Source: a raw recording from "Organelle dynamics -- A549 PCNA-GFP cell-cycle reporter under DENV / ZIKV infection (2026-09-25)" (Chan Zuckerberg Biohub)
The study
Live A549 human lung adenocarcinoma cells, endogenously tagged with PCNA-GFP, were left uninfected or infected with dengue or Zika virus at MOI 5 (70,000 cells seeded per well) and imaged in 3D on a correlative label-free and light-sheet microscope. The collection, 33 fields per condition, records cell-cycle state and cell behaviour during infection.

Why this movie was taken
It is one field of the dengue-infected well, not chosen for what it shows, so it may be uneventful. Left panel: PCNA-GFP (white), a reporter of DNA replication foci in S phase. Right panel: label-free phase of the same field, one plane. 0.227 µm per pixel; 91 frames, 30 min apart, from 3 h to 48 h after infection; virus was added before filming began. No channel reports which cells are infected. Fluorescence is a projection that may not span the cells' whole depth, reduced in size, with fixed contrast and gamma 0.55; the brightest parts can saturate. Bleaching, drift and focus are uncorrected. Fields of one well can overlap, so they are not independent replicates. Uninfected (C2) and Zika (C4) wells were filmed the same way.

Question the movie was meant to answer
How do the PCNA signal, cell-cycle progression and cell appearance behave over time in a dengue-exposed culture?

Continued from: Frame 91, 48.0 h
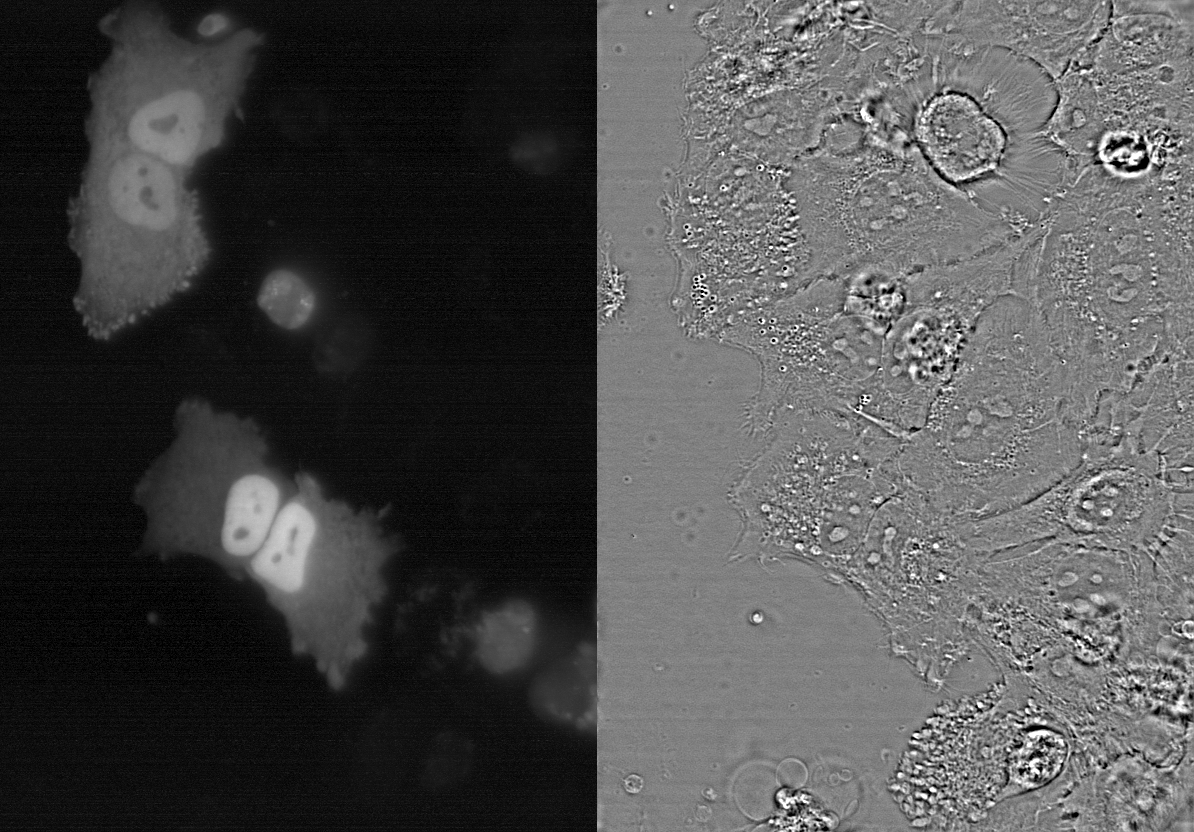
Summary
PCNA clamps load at replicating DNA, forming foci in S phase, and disperse when synthesis ends, so PCNA-GFP follows each labelled A549 cell through its cycle. At 3 h the cells were out of step. Two upper cells finished S phase at 4–6 h and divided by 6.5 and 8 h. One daughter pair, with lobed nuclei, replicated from about 13 to 25 h and divided by 28 h. Of the other pair, one sister entered S and the other stayed smooth; both probably died at 20.5–22 h, with fragmentation and blebbing that fit apoptosis. A labelled cell at the right edge was already dying at 17.5 h.

Three other cells finished S phase (central at 13–14 h, margin at 20 h, lower-right at 22 h) but never visibly divided. They died at about 29.5, 30 and 40.5 h, the margin cell's death being inferred from its collapse. The four daughters born at 28 h remained spread with smooth, nucleolated nuclei and no foci through 48 h, consistent with a prolonged G1 or arrest. Cells without detectable GFP divided at about 22–23.5 h and probably 39 h, while others died. Corpses lingered for hours while slowly losing GFP.

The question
This movie answers partly. It shows clearly that cells in a dengue-exposed culture can enter and complete S phase (5–20 h; 13–25 h), divide (6.5, 8, 23.5 and 28 h), stall after replication, and die (from 17.5 h onward). By 48 h no PCNA-GFP cell shows S-phase foci, and phase shows corpses, vacuoles and granular cells. Whether cycling truly declines is uncertain with so few labelled cells. Three uninfected fields filmed the same way are nearly confluent at 48 h with almost no corpses, and labelled cells there still replicate or divide after 40 h; two other dengue fields also collect corpses. That contrast fits a dengue effect but cannot prove it: there is one well per condition, fields may overlap, and infection is unmarked. PCNA brightness also cannot be read as protein amount.

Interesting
1. Fate after S phase splits. Four cells divided about 1.5–2.5 h after S phase; three waited roughly 10–19 h, then died. Another dengue field has a cell that finished S phase by 14.5 h and fragmented by 23.5 h. Stalling alone need not kill: one uninfected cell stayed undivided for about 7 h after S phase, then replicated again and survived. G2 arrest may commit exposed cells to death, perhaps through unrepaired DNA damage. The pattern is small and its cause unknown. Test: score replicate wells, add a cyclin B1 or γH2AX reporter, and stain for dengue NS3 or double-stranded RNA afterwards.

2. Sisters share fates. The lobed sisters entered S and mitosis nearly together, and the other pair probably died within about 1.5 h of each other. Their four daughters then all paused for 20 h, versus a parental G1 of about 6 h. In one uninfected field, three of four daughters born near 25 h entered S within about 11 h and one never did, so a long pause is not specific to dengue. Inherited p53/p21 or death regulators could explain this; moderately sure. Test: lineage tracking with p21 and CDK2 reporters.

3. The margin cell's PCNA dispersed briefly at 17 h before large late foci formed; its graininess halved and recovered within an hour. The central nucleus reached similar large foci without such a gap. This may be a gap between the mid and late replication programs, or a checkpoint pause; low confidence from one cell. Test: faster 3D imaging with EdU pulses and ATR inhibition.

